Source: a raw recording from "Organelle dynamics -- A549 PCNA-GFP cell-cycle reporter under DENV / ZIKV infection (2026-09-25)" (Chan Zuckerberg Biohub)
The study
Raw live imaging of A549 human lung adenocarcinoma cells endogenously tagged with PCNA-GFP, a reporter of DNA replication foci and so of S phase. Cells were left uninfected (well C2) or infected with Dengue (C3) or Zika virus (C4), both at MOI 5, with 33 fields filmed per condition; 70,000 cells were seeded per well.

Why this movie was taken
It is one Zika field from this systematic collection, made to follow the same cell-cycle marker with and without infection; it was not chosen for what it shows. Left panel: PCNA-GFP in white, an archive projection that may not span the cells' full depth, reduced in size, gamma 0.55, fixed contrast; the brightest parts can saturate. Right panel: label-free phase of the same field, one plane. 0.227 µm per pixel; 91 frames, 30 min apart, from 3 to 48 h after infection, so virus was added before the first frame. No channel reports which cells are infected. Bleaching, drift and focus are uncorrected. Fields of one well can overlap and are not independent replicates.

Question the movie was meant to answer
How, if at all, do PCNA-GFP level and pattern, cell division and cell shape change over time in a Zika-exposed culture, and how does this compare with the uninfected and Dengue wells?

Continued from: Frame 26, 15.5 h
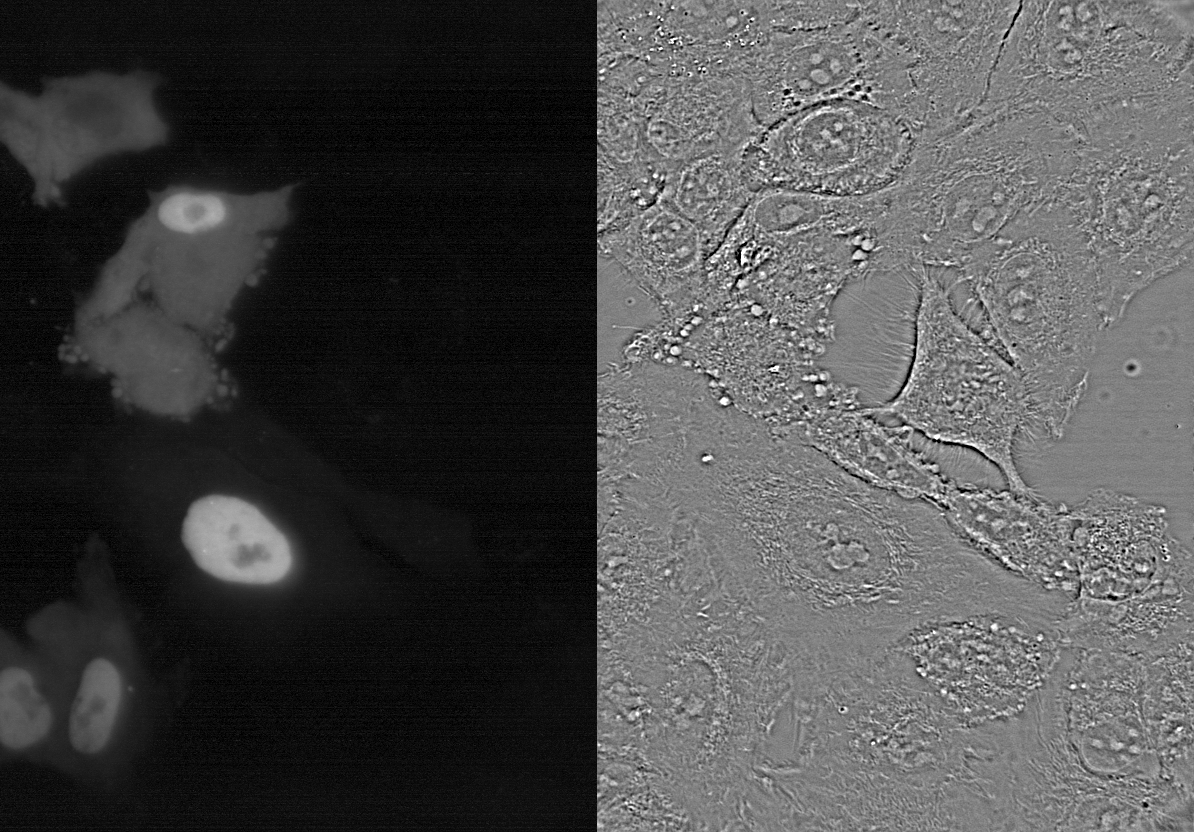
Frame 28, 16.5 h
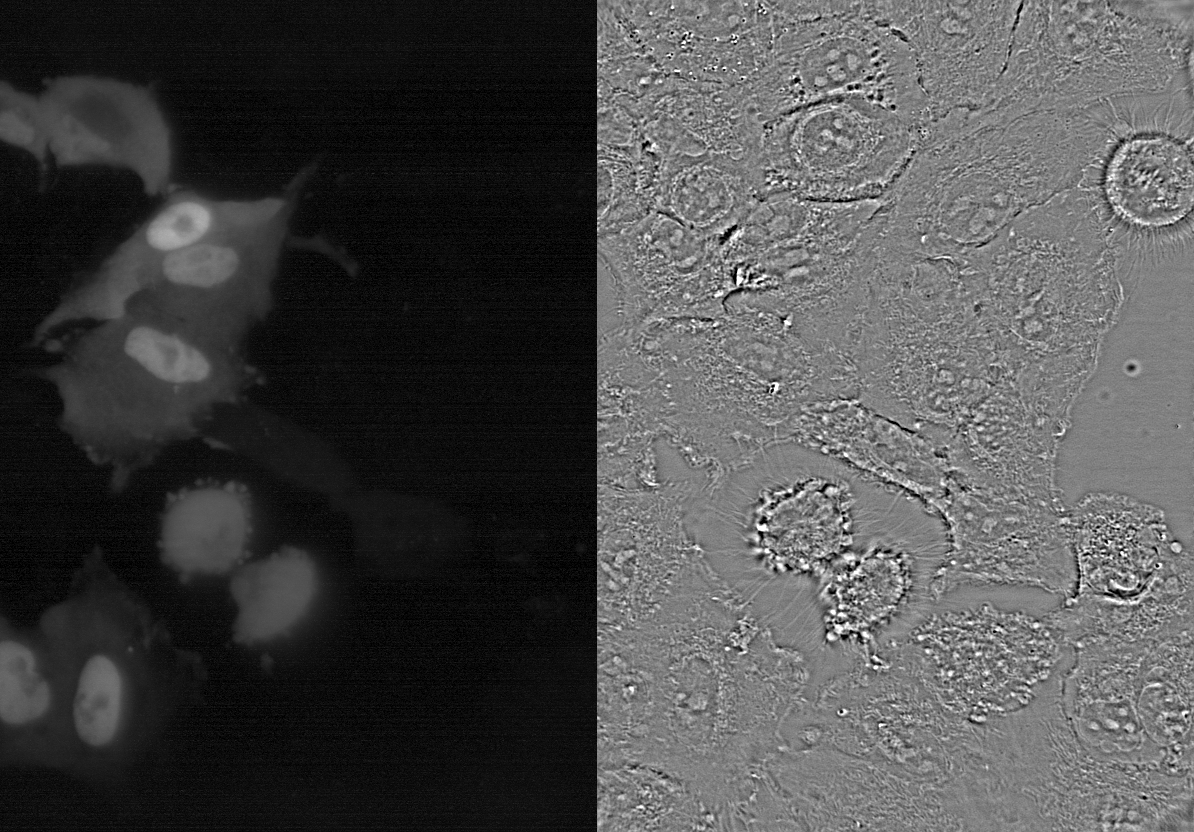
The largest tagged cell leaves G2 and divides quickly. Its PCNA is still nuclear with nucleolar gaps at 15.5 h, but fills the retracting cell by 16.0 h, as expected once the envelope breaks down. By 16.5 h two blebbing daughters have formed, both with diffuse PCNA. G2 therefore lasted roughly 2–3 h, and all four cells seen finishing S phase have now divided.

The elongated cell's daughters rebuild importing nuclei: PCNA is concentrated there by 16.0 h and somewhat more by 16.5 h, with no foci. They now resemble their persistently smooth neighbour, again favouring G1.

An untagged cell at the upper-right edge rounds on radial retraction fibres by 16.5 h, probably entering mitosis. The central untagged cell, which had lost its nucleoli and contracted, is already flattening at 16.0 h. By 16.5 h two adjoining nuclear territories with small or indistinct nucleoli occupy its place, so it has probably divided between frames. A mitosis that fits within about an hour can easily pass between images 30 min apart. I still see no convincing death or cycle block, though infection status remains unknown.

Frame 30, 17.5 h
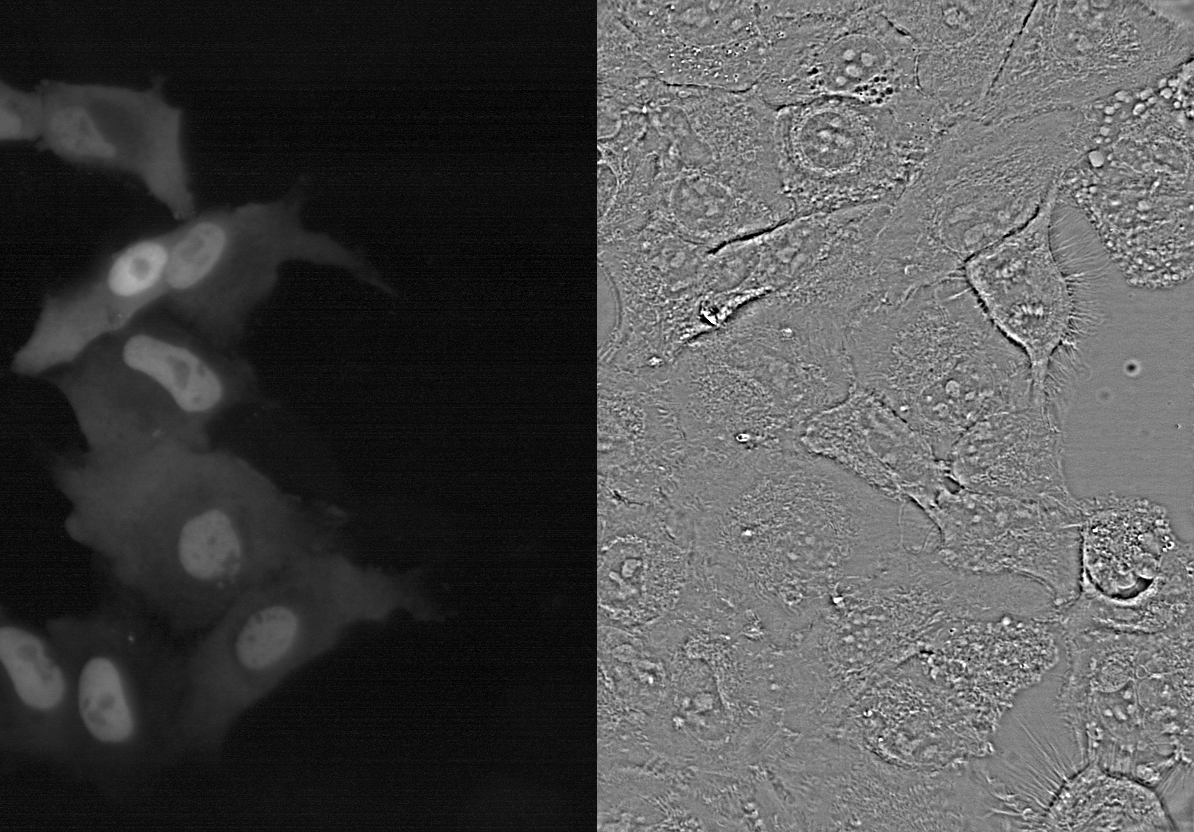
The largest cell's two daughters complete mitotic exit, so every clearly visible tagged nucleus now lacks replication foci, consistent with G1. They flatten by 17.0 h, when PCNA is only faintly concentrated in nuclei dotted with small gaps. By 17.5 h the contrast with the cytoplasm is much stronger, as expected when rebuilt envelopes import PCNA. Those gaps, probably re-forming nucleoli, should not be read as S-phase foci. The other tagged daughters and the persistent smooth cell keep even nuclear PCNA. The lack of S phase reflects a few cells dividing close together, so it does not show a replication block.

Untagged cells keep dividing. A clear border now separates the two daughters of the central cell. The rounded cell at the upper-right edge is blebbing by 17.0 h, as after cytokinesis, and the visible daughter is respreading by 17.5 h. A cell along the open edge has lost its nucleoli by 17.0 h. At 17.5 h it is drawn in on retraction fibres and holds two separated bright bars, probably sister chromosome sets in anaphase. Another cell contracts at the bottom right. One compact, vesicle-filled cell at the right stays contracted without cleaving and could be stressed, but neither death nor infection is established.

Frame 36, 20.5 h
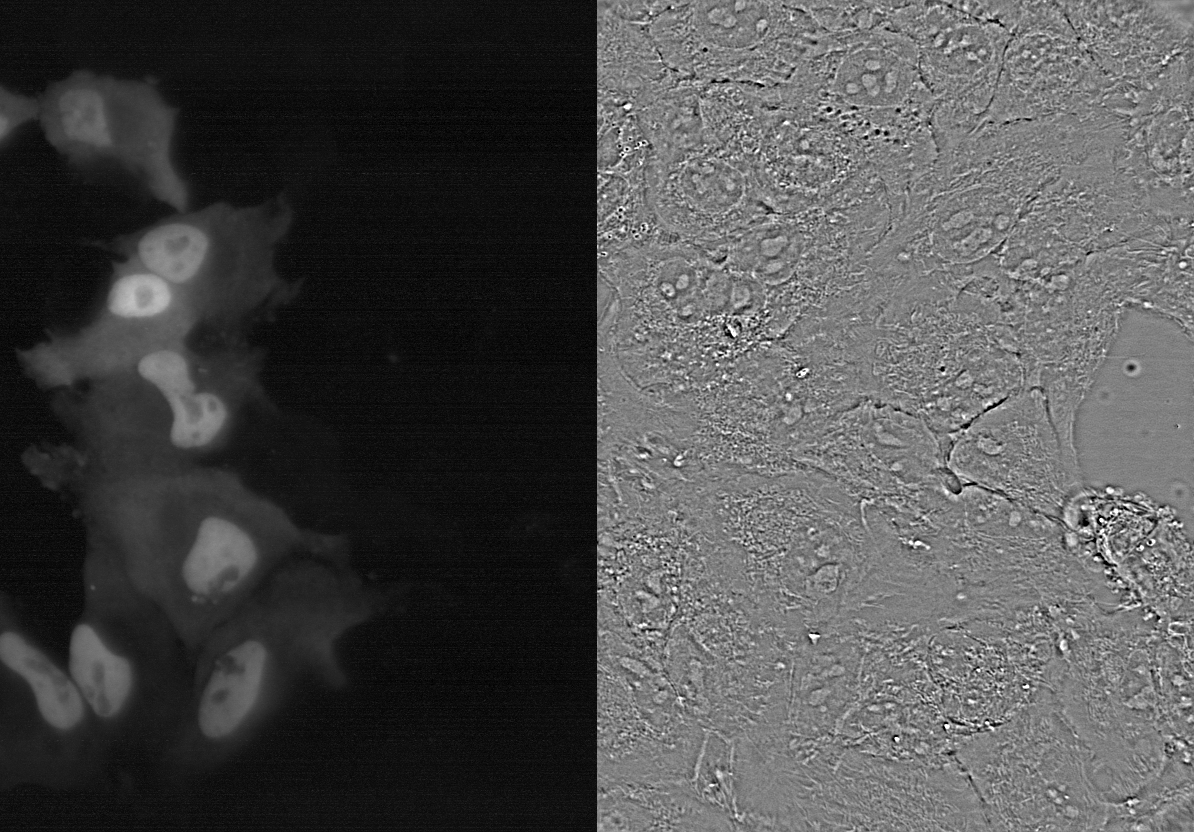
The tagged daughters settle into G1. PCNA stays smooth, with no replication foci, about 4 h after the last of these divisions. In the largest cell's daughters, the nuclei enlarge, and in the lower one many small PCNA-free gaps give way to fewer, larger ones by about 19 h, as expected when re-formed nucleoli fuse. Small PCNA-positive bodies persist beside a dark indentation in the upper daughter's nucleus; they could be micronuclei or nuclear lobes.

The elongated nucleus above progressively narrows at its waist into a dumbbell. Crowding, cytoskeletal tension or a post-mitotic lobe could cause this. Pressure from viral membranes is only a guess, and this is not mitosis, since PCNA stays nuclear.

Untagged cells still divide. The open-edge cell, in probable anaphase at 17.5 h, is flat by 18.0 h, and a border separates its two daughters by 18.5 h. A top cell loses its nucleoli at 19.0 h, contracts around condensed chromosomes at 19.5–20.0 h, and is replaced at 20.5 h by flat cells, one with the many small nucleoli typical of a new daughter. Exposure has therefore not stopped mitosis across the field. The compact, vesicle-filled cell loosens by 20.5 h; death remains unproven.

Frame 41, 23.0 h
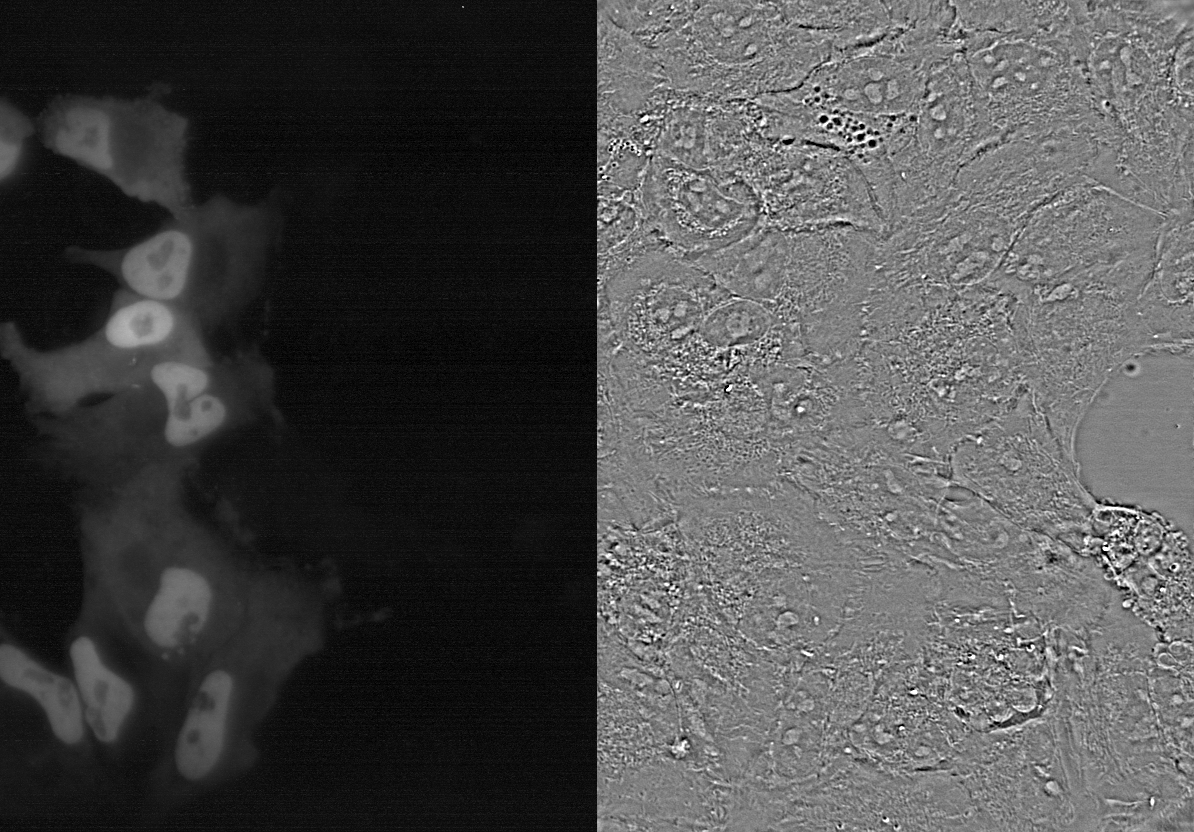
The tagged cells remain in G1: every clear nucleus keeps smooth PCNA around nucleolar gaps, without foci. The largest cell's daughters are now about 6.5 h past division, so this is not yet evidence of a block.

The dumbbell nucleus does not pinch apart. It shortens, and its narrow waist widens into a deeply lobed, kidney-like body, so the constriction was a reversible deformation. A rounded, PCNA-poor cytoplasmic zone lies in its concavity, with a fainter one beside the large nucleus below. Both match granular cytoplasm in phase, probably organelle-rich areas that exclude PCNA. In other work on A549 cells, Zika replication vesicles gather on one side of the nucleus, at the centrosomal region, as infection proceeds [PMC13288479]. The zones fit that arrangement, but ordinary centrosomal organelles or an overlapping cell could look similar.

The small PCNA-positive bodies persist beside the large nucleus, keeping micronuclei plausible. Vacuoles or droplets in the top cell become more prominent, and a second, granular cell draws in at the lower right without cleaving, suggesting stress. I see no clear division or lysis.

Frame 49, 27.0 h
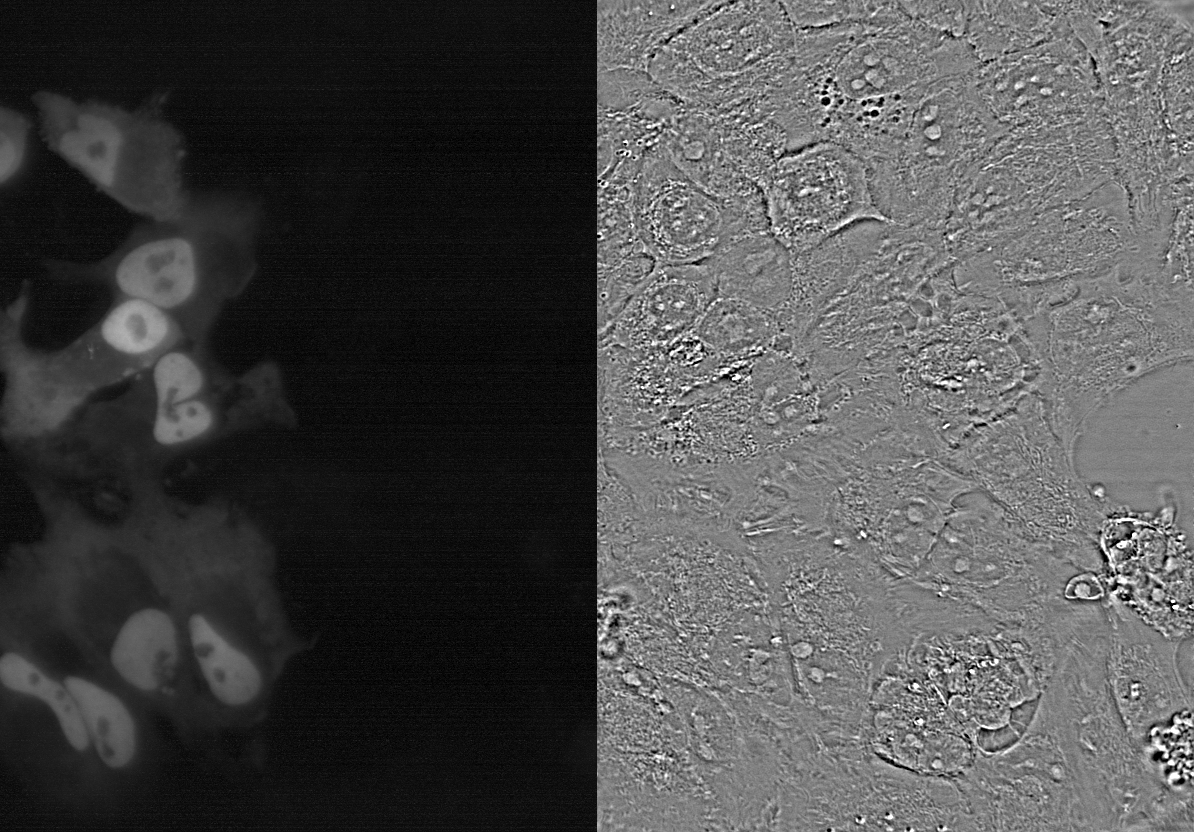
Division continues beside growing stress. An upper-right untagged cell, with no nucleoli left at 24.0 h, draws in by 24.5 h around a bright band of what are probably aligned or separating chromosomes. By 25.0 h a new border crosses its place, and two nuclei with nucleoli later lie on either side.

Other untagged cells look stressed, and some are probably dying. The granular lower-right cell draws in by 24.5 h and becomes a lobed, vesicle-packed mass beside a crescent-shaped clear space, perhaps a vacuole or an engulfed neighbour. Blebbing bodies appear at the left and lower-right edges by 25.5 h, suggesting apoptosis. A central-right cell shrinks inside a ring of clear chambers, then partly relaxes by 27.0 h. In neural progenitors Zika induces large vacuoles [PMC9555206], but these could be gaps between retraction strands.

The PCNA-poor zone beside the large nucleus grows and sharpens, and a similar zone develops by its neighbour from about 26.5 h. Expanding organelle-rich cytoplasm, possibly remodelled ER, now seems likelier than simple overlap, but is unproven.

Every clear tagged nucleus still lacks replication foci, about 10.5–14 h after division. Six daughters in uninfected fields of this experiment began S phase about 5.5–9 h after theirs, so G1 appears prolonged here.

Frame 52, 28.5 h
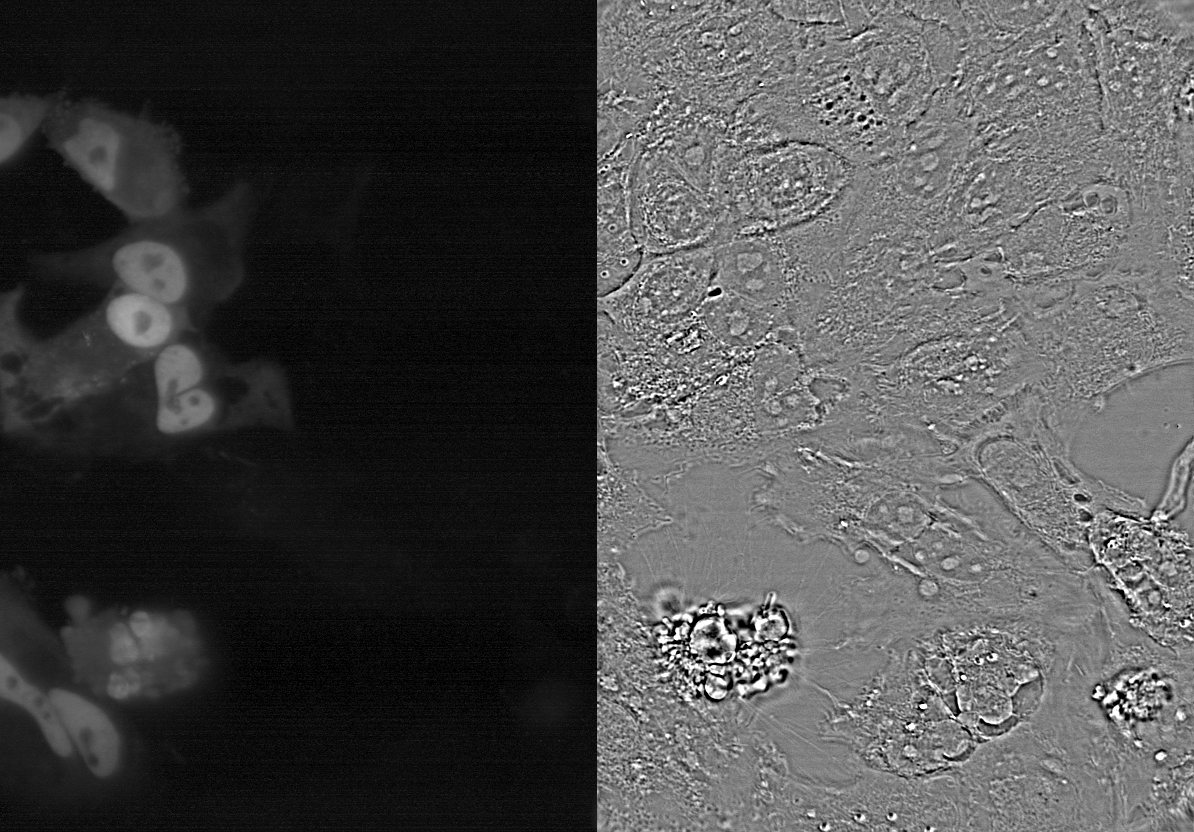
The largest tagged cell's two G1 daughters die, probably by apoptosis, about 12 h after their birth. Both nuclei are still whole, with smooth PCNA, at 28.0 h, although the right daughter has begun to draw in its upper margin. By 28.5 h both nuclei are gone, replaced by one blebbing mass that leaves retraction fibres on the exposed substrate. PCNA sits in several rounded bodies within it, as expected if caspases have dismantled and fragmented the nuclei. This is not mitotic rounding, in which PCNA would spread diffusely, and neither cell showed S phase first.

Sisters often die close together in other work because they inherit similar protein levels. Their PCNA-poor perinuclear zones persist until the collapse, which fits Zika-induced ER injury but does not establish it.

The other tagged nuclei, including the lobed one with a similar zone, remain intact and free of foci. The contracted upper untagged cell rounds out into an oval without dividing; it is still alive, but whether it is recovering cannot be told.

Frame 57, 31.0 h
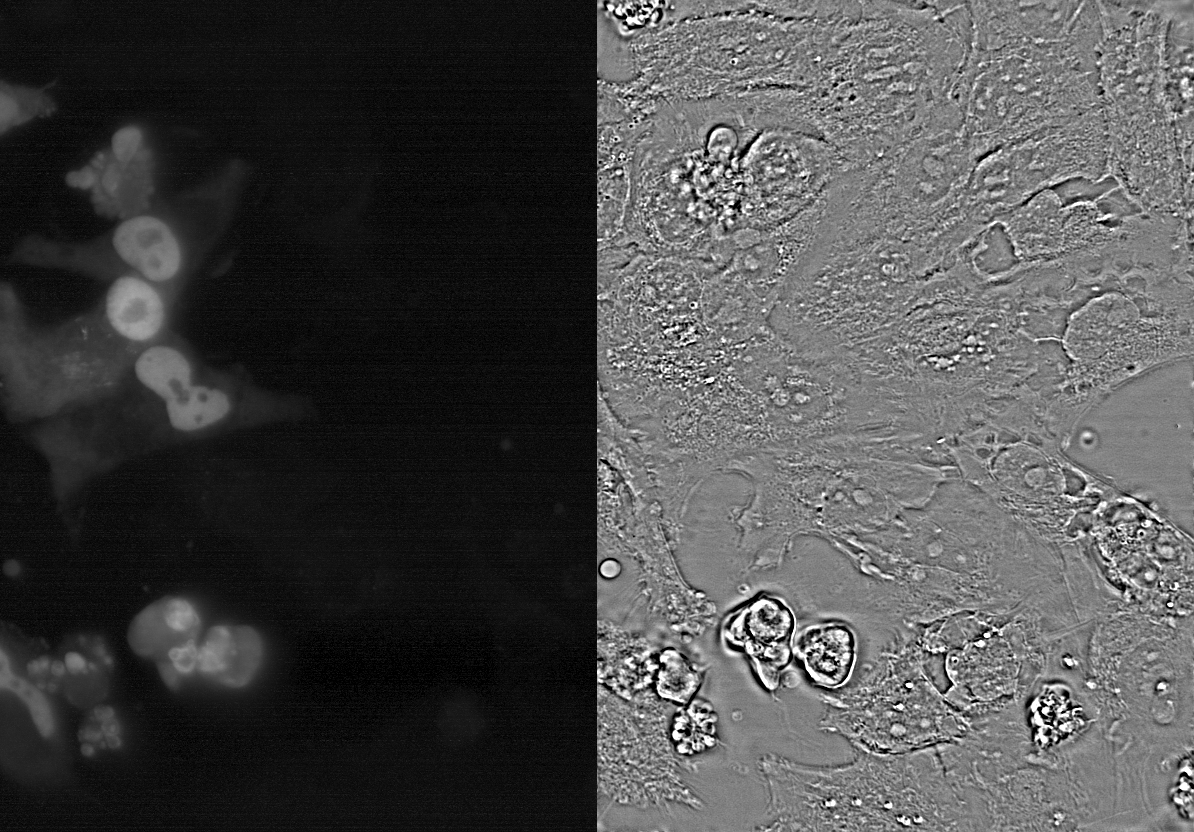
Death is spreading through the tagged G1 cells. Beside the first dying pair, the oval nucleus, one of the lower-left cell's daughters, is intact at 29.0 h; by 29.5 h, about 16.5 h after its birth, it is replaced by a cluster of PCNA-filled blebs that later separate into groups. Between 30.5 and 31.0 h a daughter of the upper-left cell collapses the same way, about 16.5 h after division. Each intact nucleus is lost within one 30-min step, with no S-phase foci beforehand, which fits caspase-driven apoptosis after a slow, invisible commitment phase.

The first pair throws out beaded, PCNA-containing extensions by 29.0 h, then mostly draws them back and rounds into two smooth bodies. These may be apoptotic protrusions or material caught on retraction fibres. The bodies still hold PCNA, so complete lysis is unlikely yet.

Untagged blebbing cells also appear at the top edge and lower right. This clustering fits Zika-induced death, but light or culture stress remain possible. The adjacent elongated nucleus and the three central ones survive; the lobed nucleus stretches again without separating.

